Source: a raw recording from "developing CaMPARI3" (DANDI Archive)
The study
CaMPARI is a fluorescent calcium sensor that violet light converts permanently from green to red while calcium is high. It also dims reversibly when it binds calcium, the opposite sign to GCaMP. To develop CaMPARI3, the authors expressed CaMPARI1 and candidate variants in mice with viral vectors and compared them by two-photon imaging of visual cortex.

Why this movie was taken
It is one of many recordings made for that comparison, here of CaMPARI1 after local AAV injection, in primary visual cortex of a living mouse, 100 µm deep by the recording's name, excited at 950 nm. Whether stimuli were shown, and whether it precedes or follows any photoconversion, is not stated. Left: fluorescence. Right: the same area, with dimming below each pixel's 85th percentile in this clip shown as white, in units of estimated noise. The clip lasts 29.8 s: 150 frames, 0.2 s apart, each averaging 6 raw frames, smoothed in time and space. It is a central crop of a longer recording, and the excerpt was placed using the authors' traces, so it is not a random sample. Motion and bleaching are uncorrected; noise mottle, tissue movement, stray light and vessel shadows can appear on the right. No scale is recorded.

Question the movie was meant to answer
Does CaMPARI1 fluorescence change locally over time in this field, and if so where, when, and can it be told from noise or movement?

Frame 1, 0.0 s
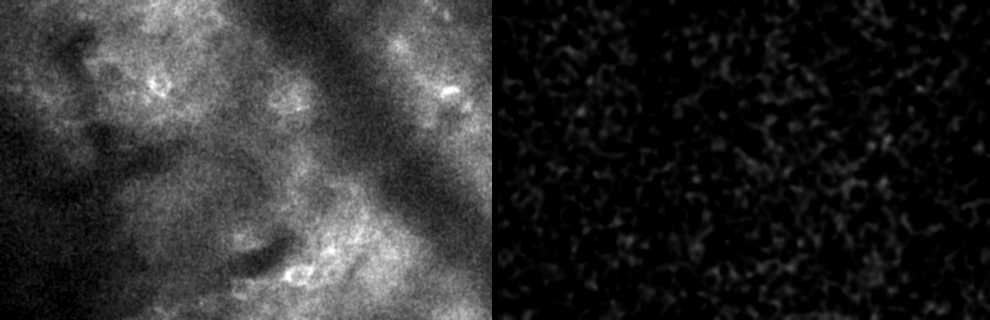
In the superficial visual cortex of this living mouse, neurons infected by the AAV fill their cytoplasm with CaMPARI1. At about 100 µm, near the border of layers 1 and 2, most of that label should lie in neuropil, the mesh of dendrites and axons, with a few cell bodies among it. The frame fits this: diffuse fluorescence surrounds a few compact or ring-shaped profiles, probably somata whose nuclei hold less sensor. A broad unlabelled band crosses the tissue, probably a blood vessel or its shadow, and smaller gaps may be other vessels.

When a neuron fires, calcium enters through voltage-gated channels and is then pumped out or buffered. Calcium binding dims CaMPARI1, so an active cell should darken within its own outline and recover over roughly seconds. Violet light during high calcium would also convert the sensor permanently, but nothing here shows whether that has happened. Brightness alone reports expression as much as calcium, so only change over time is informative.

At this moment no cell or patch of neuropil shows convincing dimming. The dimming map holds only weak, scattered mottle that does not follow the somata, as expected from noise. The tissue is therefore near its fluorescent baseline, with no calcium rise detectable above noise.

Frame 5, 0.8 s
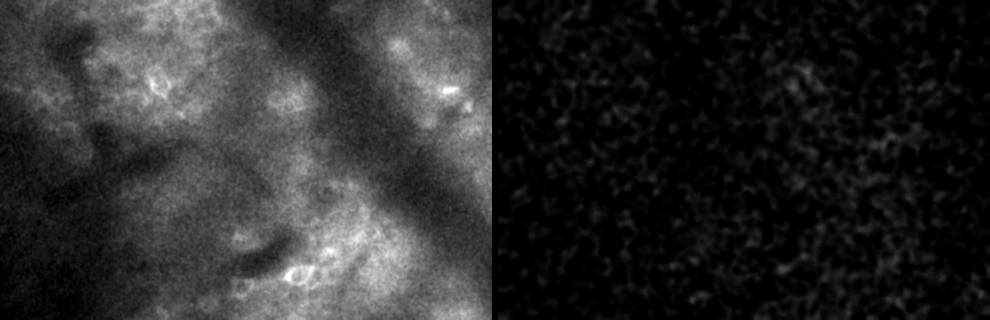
The neurons are still at rest as far as this sensor can tell: no cell raises its calcium above noise. A faint cluster of dimming builds up from 0.2 to 0.8 s over the upper part of the rounded cell-like profile beside the large vessel and over the edge facing the vessel. CaMPARI1 would darken like this if spikes or synaptic input let calcium into that cell, so the patch deserves watching.

However, the whole field is slightly dimmer at this time, by about 1.5%, and the unlabelled vessel, where little sensor should be present, loses about 4%. Once the shared change is allowed for, the profile is down only about 3%, which is within ordinary local fluctuation. A similar faint spot persists inside the vessel band, as expected from noise carried along by the temporal smoothing. Spread across the whole profile, followed by recovery while the vessel stays steady, would be needed to favour calcium.

The other bright somata and the surrounding neuropil show no coherent dimming, so there is no sign of field-wide activity.

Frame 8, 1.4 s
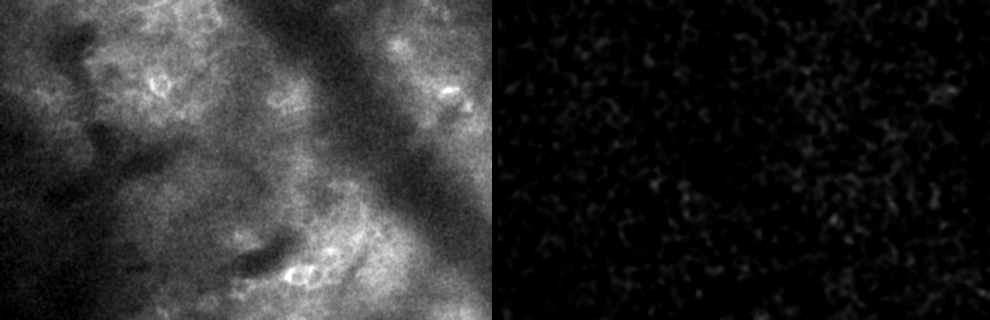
The neurons show no resolvable calcium event. The faint dimming over the rounded profile beside the large vessel weakens by 1.0 s and merges into the mottle by 1.2–1.4 s, without ever spreading across the cell. A small, brief calcium entry that was then cleared cannot be excluded, but a partial patch barely above noise that fades as the whole field brightens is better explained by smoothed noise and a shared change in signal.

A tiny spot strengthens in the neuropil between the vessel and the bright somata by 1.4 s, but it is smaller than a cell body and no stronger than earlier flecks. The ring-shaped somata keep their brightness and outlines.

The mottle becomes slightly sparser across much of the field, including over the vessel. Such a shared change suggests a small drift in overall signal or focus rather than neurons recovering together.

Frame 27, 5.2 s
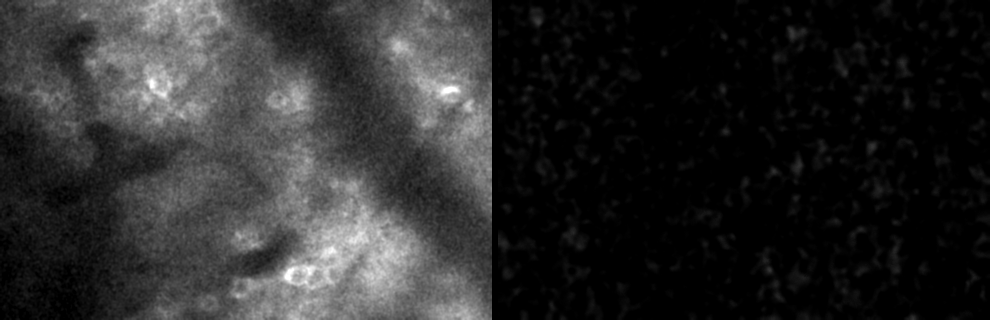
Among the neurons, one soma now gives the only plausible hint of a calcium rise: a ring-shaped cell in the bright cluster beside the small vessel. Faint dimming gathers over it by 3.2 s, forms a compact patch of roughly cell size at 4.0 s, and has mostly dispersed by 4.6–5.2 s. A weak spike-driven calcium entry, followed by clearance, could dim CaMPARI1 on this timescale.

Still, the cell loses only about 6% of its fluorescence, no more than many unresponsive patches of tissue fluctuate, and the patch is only slightly stronger than flecks over the large unlabelled vessel at 2.6 s. Sideways movement is a poor explanation, because the tissue hardly shifts. Noise or a weak transient remain, so this is only a candidate.

The neuropil spot from 1.4 s is still present at 2.0 s but gone by 2.6 s, and flecks over the bright cell across the large vessel at 2.0 s are equally brief. No coordinated dimming links the somata or neuropil.

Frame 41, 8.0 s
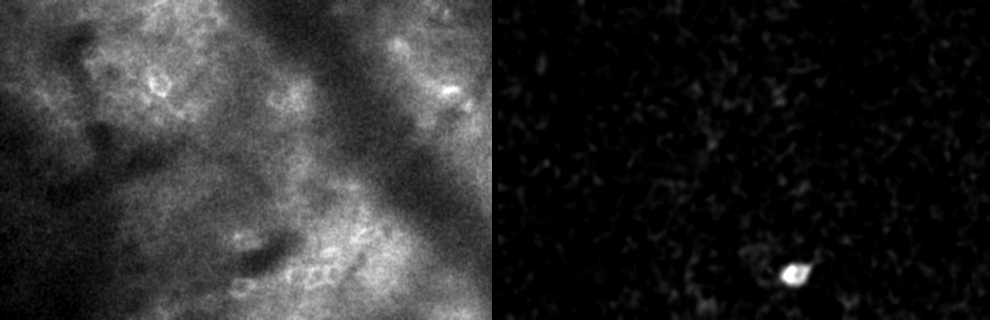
One neuron now shows a convincing calcium rise: the brightest ring-shaped soma in the cluster beside the small vessel. It stays at baseline through 7.0 s, dims clearly by 7.6 s and strongly by 8.0 s, when its rim has lost its extra brightness and resembles its neighbours'. The dimming fills the cell's outline with a weaker spot inside, as expected if calcium-bound CaMPARI1 is mainly in cytoplasm around a sensor-poor nucleus. A short taper at one corner could be the base of a dendrite.

Adjoining ring-shaped somata keep their brightness and position, which argues against movement, focus drift or bleaching. A burst of spikes admitting calcium through voltage-gated channels is the likely cause, though spikes are not measured here. The weak 3.2–4.6 s patch in this cluster was far fainter and remains unproven. Faint dimming near the small vessel is not distinguishable from slight movement, and the surrounding neuropil shows no matching response. Recovery is not yet visible.

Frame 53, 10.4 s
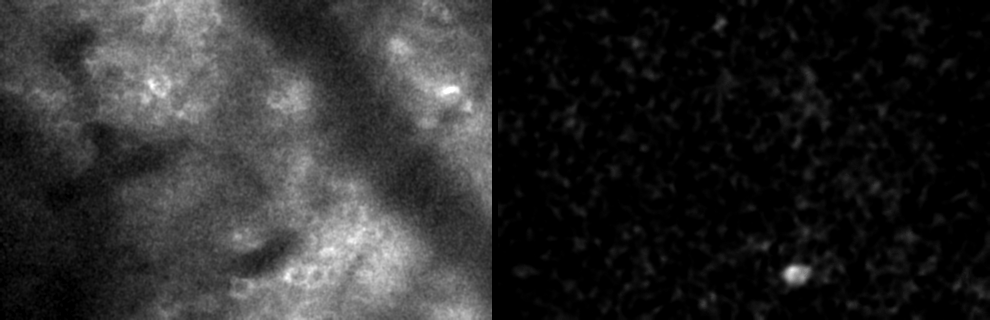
The active neuron passes its calcium peak and recovers only in part. Its fluorescence is lowest at 8.4 s, down about 22%, comes back to about 15% below rest by 9.2 s, and then sits on a shelf near 13% through 10.4 s, so more than half of the response is still present. The onset took about a second, because spikes admit calcium quickly, while pumps, exchangers and buffers lower it gradually. CaMPARI1 also unbinds calcium slowly (PMC6202339), so this is not the true clearance rate. The shelf could reflect that slow release or further, weaker spiking; the movie cannot separate them.

As the response fades, a hollow centre emerges at 9.2–10.0 s, supporting a cytoplasmic signal around a sensor-poor nucleus. The side opposite the taper stays strongest, perhaps because it holds more sensor. The hollow is less clear by 10.4 s, which could be noise or slower nuclear recovery.

The taper persists through 8.8 s and then fades, consistent with a proximal dendrite, though it is close to noise. Neighbouring somata show no matching dimming, so the response remains confined to one cell.

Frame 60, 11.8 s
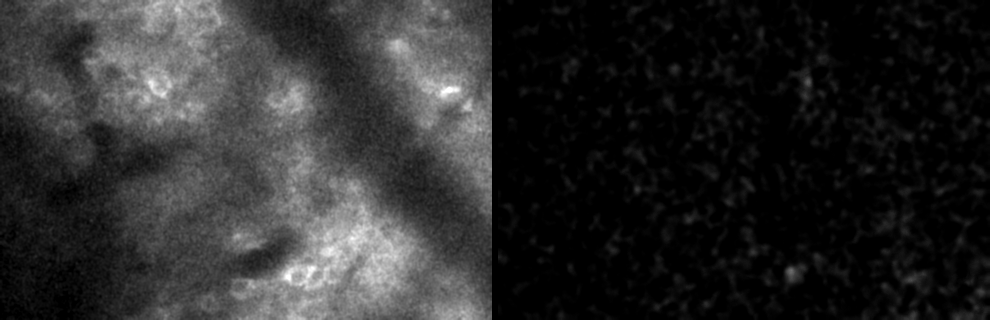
The active neuron resumes its recovery and has regained about three quarters of its lost fluorescence, so calcium is falling and much of its CaMPARI1 has released the ion. The shelf lasts through 10.6 s, with fluorescence about 12% below rest; the deficit then shrinks steadily to about 9% at 11.2 s and under 6% at 11.8 s, while the bright rim reappears beside the neighbouring ring-shaped soma. No second deepening marks another strong burst, but the shelf followed by renewed recovery would fit a short run of weaker spikes after the first burst. Return of the rim in the same place supports reversible calcium binding over bleaching or lasting movement.

The remaining dimming is strongest on the side facing the small vessel. Thicker or more sensor-rich cytoplasm there could cause this, and noise could too; it need not mean that calcium clears more slowly on that side.

A diffuse trace of dimming in the bright neuropil near the large vessel at 11.6–11.8 s is no stronger than mottle, so no second active site is established.

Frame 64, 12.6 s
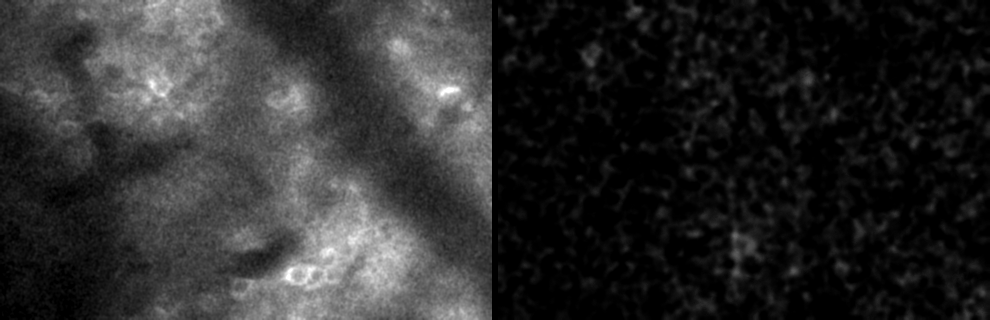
The active neuron has essentially finished recovering: its bright, closed rim is back beside its neighbour, and its dimming shrinks from a small patch at 11.8–12.0 s to a speck little above the mottle by 12.2–12.6 s, about four seconds after its peak. Most of its CaMPARI1 has therefore probably released calcium, with no sign of a second burst.

New, weaker dimming begins at more than one place. The clearest builds from 12.2 to 12.6 s over the small bright profile at the edge of the small vessel and down past the vessel's end, and that profile has lost nearly a tenth of its fluorescence. A faint ring appears beside another dark gap far across the field, and a faint patch in bright neuropil at the field's edge beyond it. Calcium rises in these cells or the adjoining neuropil are possible. Mottle also strengthens across the field as overall signal slips by one or two percent, so a shared change contributes, but the tissue hardly moves sideways and fine detail stays sharp. Reversal at each site while its surroundings hold steady would favour calcium.

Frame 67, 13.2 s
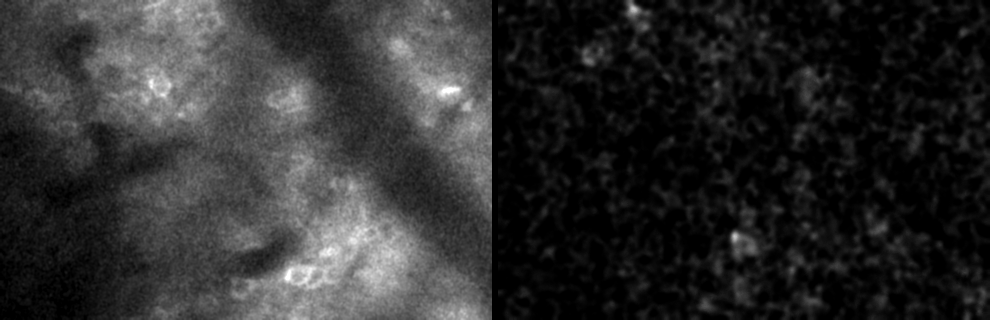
A second cell near the small vessel is now probably raising its calcium, and it is not alone. Dimming gathers over the small bright profile at the vessel's edge, strengthening most clearly by 12.8 s, then more slowly to 13.2 s. The profile loses about 12% of its fluorescence, as CaMPARI1 would when it binds calcium. The patch becomes a compact arch of roughly cell size with a weaker centre and a bright spot of dimming at one corner, fitting cytoplasm around a sensor-poor nucleus, although neuropil beside the vessel could look similar.

Over the same second, dimming deepens to about 8% at two distant sites: a compact patch in the bright neuropil at the field's edge, and a ring of cell size beside the other dark gap. Shared synaptic drive could raise calcium at all three. The whole field also dips by nearly 3% at this time, so a common optical change is a rival, but the large vessel and most tissue lose only that much. The nearby ring-shaped somata hold their positions and the first active neuron stays near baseline. None of the three has yet reversed.

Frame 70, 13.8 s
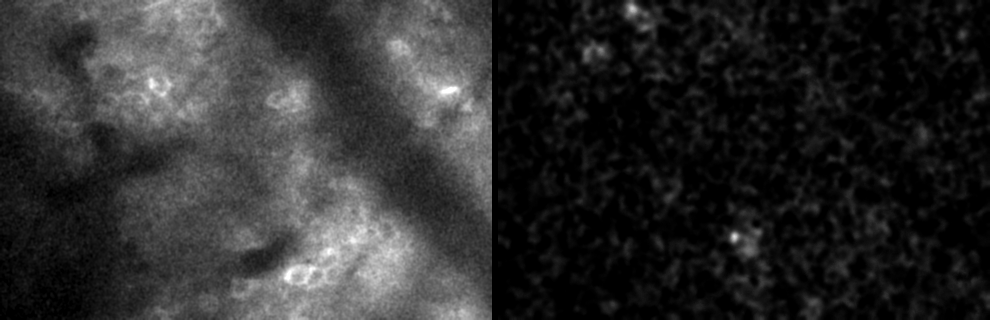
The second responding cell, the small profile at the edge of the small vessel, holds its calcium response near its peak. Its fluorescence stays about 11% below rest from 13.0 through 13.8 s. The cell-sized arch of dimming breaks up in shape, while a compact spot on one side reaches its strongest at about 13.6 s. The spot could be sensor-rich cytoplasm or a process. The vessel and nearby ring-shaped somata stay in place, which supports calcium over movement, but recovery has yet to show.

The patch in bright neuropil at the field's edge also peaks at about 13.6 s. Its dimming now curls round a darker centre on its inner side, as a soma with a sensor-poor nucleus might. The ring beside the other dark gap holds steady at about 8%. Three separate sites peaking together could share synaptic input. The overall signal is also at its lowest just now, about 3% down, and that coincidence prevents certainty, though these sites lose several times more than the tissue around them.

Faint dimming over the rounded profile beside the large vessel fades into mottle. The first active neuron stays near baseline.

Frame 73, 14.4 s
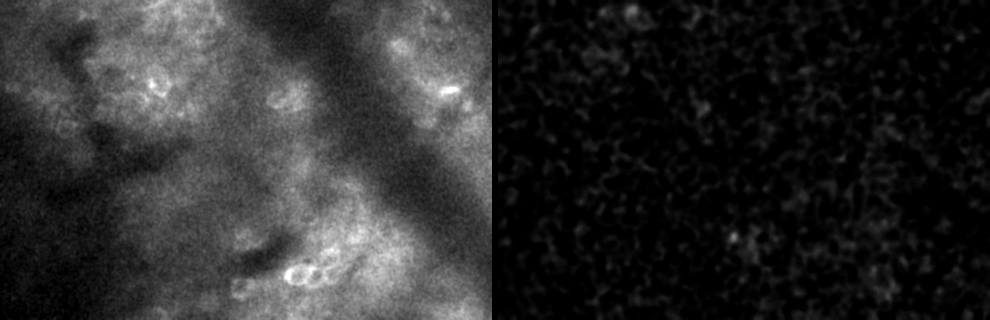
The second responding cell, the small profile at the edge of the small vessel, begins to recover, so calcium there is probably falling and CaMPARI1 is releasing it. Its broad dimming holds until 14.0 s, then eases to about half by 14.4 s. The compact spot weakens more slowly and outlasts it, perhaps marking sensor-rich cytoplasm or a process. With a build-up from about 12.2 s, the response is above half its peak for roughly two seconds, plausible for one weak calcium transient.

The ring beside the other dark gap and the patch in neuropil at the field's edge also begin to recover, the edge patch losing only about a third of its dimming by 14.4 s. Mottle thins across the field over the same interval as overall signal comes back. Shared synaptic drive would explain three sites rising and falling together. A small, reversible optical change would link them too, although it would have to spare the other somata and the tissue between, and the tissue does not move sideways. The second response is therefore probable rather than certain. The first neuron stays near baseline, and faint flecks in the bright neuropil remain within noise.

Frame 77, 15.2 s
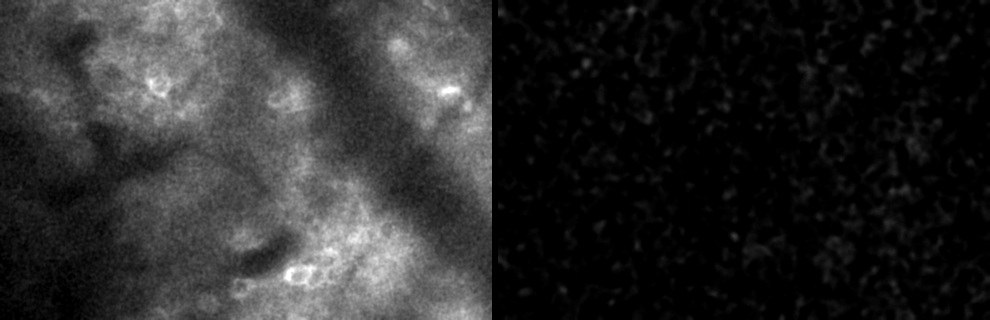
The second responding cell, at the edge of the small vessel, has now returned close to its resting fluorescence, so any calcium rise there has largely cleared and most of its CaMPARI1 has probably released the ion. Its compact spot fades steadily from 14.4 s to a trace by 15.2 s. The patch in neuropil at the field's edge lingers through 15.0 s before falling to mottle, so the two sites do not recover in strict step. That slightly weakens a single shared shift as the explanation, but both signals are too faint to settle it.

A diffuse, broken patch gathers from 14.8 to 15.2 s over the bright neuropil beside the ring-shaped somata, possibly overlapping the dimmest of them. Weak synaptic calcium entry could do this, but the patch is no stronger than the mottle, and faint dimming over the unlabelled small vessel is similar. The first active neuron keeps its bright rim, with no second burst.

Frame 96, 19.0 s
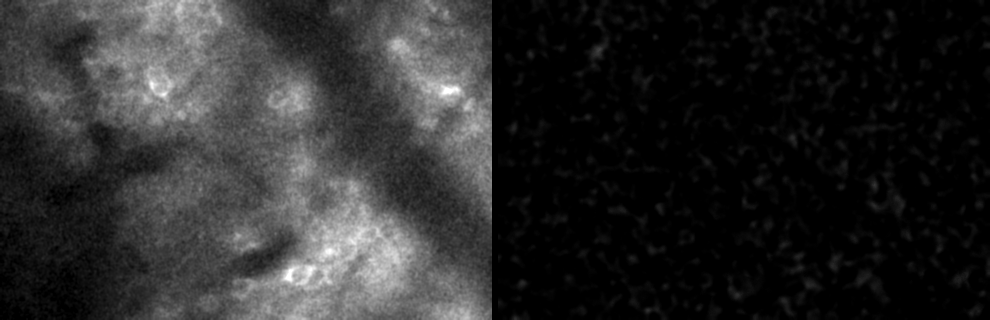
A third cell now probably has a calcium transient: the small ring-shaped soma just past the end of the small vessel, separate from the two earlier responders. It is near baseline at 16.2 s. By 17.2 s, when its fluorescence is about 13% down, a dimmed ring with a weak centre, fitting calcium-bound CaMPARI1 in cytoplasm around a sensor-poor nucleus, follows its outline. The ring becomes patchy by 17.8 s and leaves a remnant along one side at 18.4 s. At 19.0 s little stands above the mottle, but the cell's fluorescence is still about 6% below rest. A brief burst of spikes would explain the rise within a second, and calcium clearance followed by slow unbinding from the sensor the more gradual recovery, half complete after about a second and a half.

Mottle thins elsewhere while this cell dims, so a field-wide loss of signal cannot explain it. The neighbouring rims stay in place, making movement less likely, though a small local focus shift remains possible.

The second responding cell shows a small spot at 17.8 s, fading by 18.4 s; this could be weak renewed calcium entry, but is unproven. The neuropil patch from 15.2 s disperses by 15.8 s, as expected from noise.

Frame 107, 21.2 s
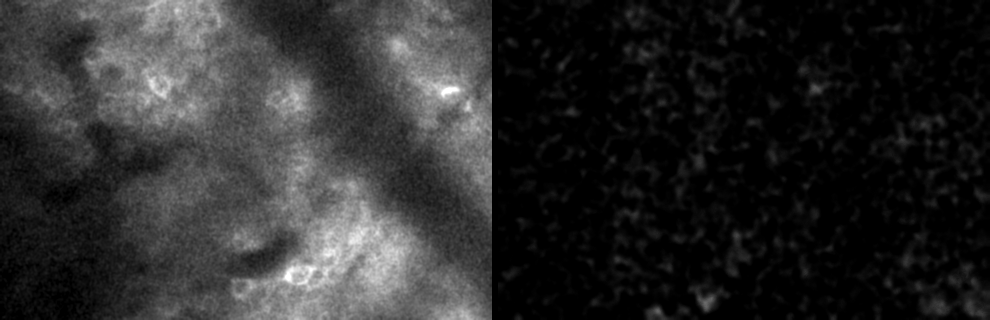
Two further sites now probably raise their calcium in turn, both beyond the end of the small vessel. At the field's edge, a compact patch of dimming appears by 19.4 s, is strong by 19.8–20.0 s and weakens by 21.2 s. That rise and partial reversal fit calcium entry and clearance, but the crop cuts the patch, so a soma cannot be told from neuropil.

As it fades, a small, dim ring-shaped profile between it and the third responder begins to darken by 20.8 s and strengthens by 21.2 s. Its outline loses contrast while the third responder's rim stays bright and in place, so a local calcium rise is more likely than movement. Its recovery is not yet visible.

Mottle thickens across the field from about 20.4 s, including over the large vessel, suggesting a small shared signal drop. This makes the faint traces near the small vessel and at the far corner unreliable. The first neuron shows no new burst.

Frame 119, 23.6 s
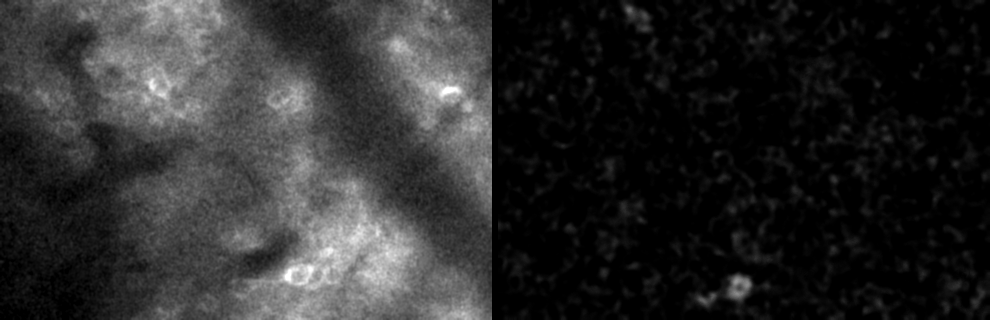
The third responder, the ring-shaped soma just past the end of the small vessel, has a second and stronger calcium rise. Its fluorescence starts to fall after 22.8 s, and by 23.6 s, down about 16%, it forms a closed ring of dimming around a weak centre and its bright rim has almost vanished. Spike-driven calcium entry into cytoplasm around a sensor-poor nucleus is the likely cause. Neighbouring somata keep their rims and mottle has thinned, so movement or a shared signal drop fits poorly. A repeat in the same cell makes chance or movement an unlikely cause.

The dim ring-shaped profile beside it stays dimmed until about 22.4 s and has only partly recovered by 23.6 s. The edge patch beyond it recovers, as expected if calcium clears and CaMPARI1 releases it.

At the second responder, the compact spot that marked its 13 s response dims again, peaks near 22.4 s and weakens by 23.2 s, probably renewed calcium entry. Across the field, the patch in bright neuropil at the far edge dims from 22.8 s in the same place as its 13 s response. Repetition there makes local activity more likely. The first neuron stays near baseline.

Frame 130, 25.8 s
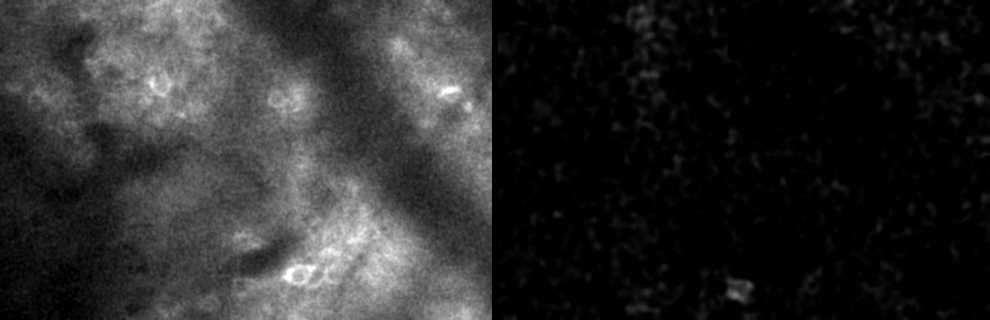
The third responder, the ring-shaped soma just past the end of the small vessel, passes its calcium peak, recovers about halfway, and then appears to begin another rise. Its fluorescence is lowest at 24.0 s, about 18% down, and climbs quickly until 25.2 s, when it is still about 9% below rest and a small off-centre patch of dimming remains. By 25.8 s dimming again spans most of the cell and its fluorescence is about 14% down. Further spikes before full recovery could cause this, but mottle also rises in parts of the field, so the rise needs to be sustained to be convincing.

The patch in bright neuropil at the far edge is now probably a responding cell. At 24.2–24.8 s its dimming closes into a ring of cell size with a weak centre and a stronger cap, about a tenth of its fluorescence, then weakens but remains visible at 25.8 s. It dimmed in the same place at about 13 s, so this site has probably had two calcium transients. At the second responder, a faint arc disappears by 24.8 s, and the dim profile beside the third responder gradually returns toward baseline. The first neuron keeps its bright rim, with no new burst.

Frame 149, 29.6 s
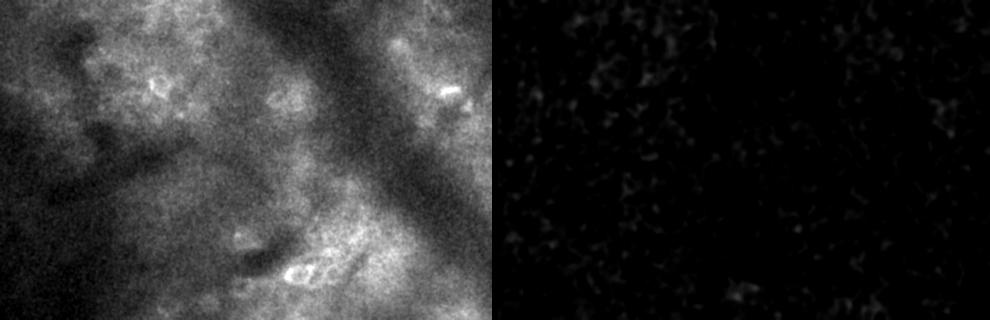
The third responder, the ring-shaped soma just past the end of the small vessel, completes a third calcium rise. Its dimming strengthens to about 26.6 s, when its fluorescence is about 18% down, matching its second response, and stays distinct at 27.0 s. It then falls to a faint closed ring by 27.6 s and is close to noise by 28.4 s, about 5% below rest. The late ring again fits calcium-bound CaMPARI1 in cytoplasm around a sensor-poor nucleus. Repeated bursts of spikes, each followed by calcium clearance and unbinding from the sensor, probably explain the recurrence.

The tissue shifts very slightly at 25.8–27 s: the large vessel brightens while neuropil across the field dims a little. That shift is far too small to remove nearly a fifth of one cell's signal while its neighbours keep their rims, and the near-complete reversal argues against bleaching.

A small spot at 29.0 s becomes a faint broken patch over this cell by 29.6 s, with fluorescence again about 9% down. A fourth rise could be starting, but it is only slightly above noise and the clip is almost over. The first neuron keeps its bright rim, and no other cell responds clearly. Its single strong response and this cell's repeated ones are the best evidence here for local calcium signals.

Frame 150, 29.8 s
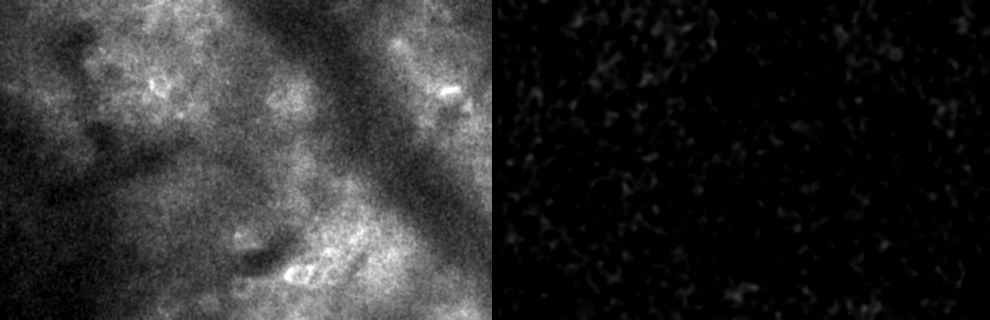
The neurons show no new resolvable calcium event in this last 0.2 s. The third responder, the ring-shaped soma just past the end of the small vessel, keeps its faint broken patch of dimming. A fourth calcium rise may be beginning there, but mottle thickens slightly across the field at the same time, including over the large vessel, so a small shared signal drop could sustain the patch. The clip ends before growth or reversal could decide.

Across the large vessel, a faint broken loop beside the brightest profile hardly changes and is no stronger than mottle, so it does not identify another active cell.

CaMPARI1 therefore does report local, reversible changes here: one strong response in the first neuron, and repeated ones in the third responder, each confined to a soma and separable from noise and movement. The weaker sites remain probable or unproven. Spiking was not measured, and no stimulus is documented, so what drove these cells is unknown.

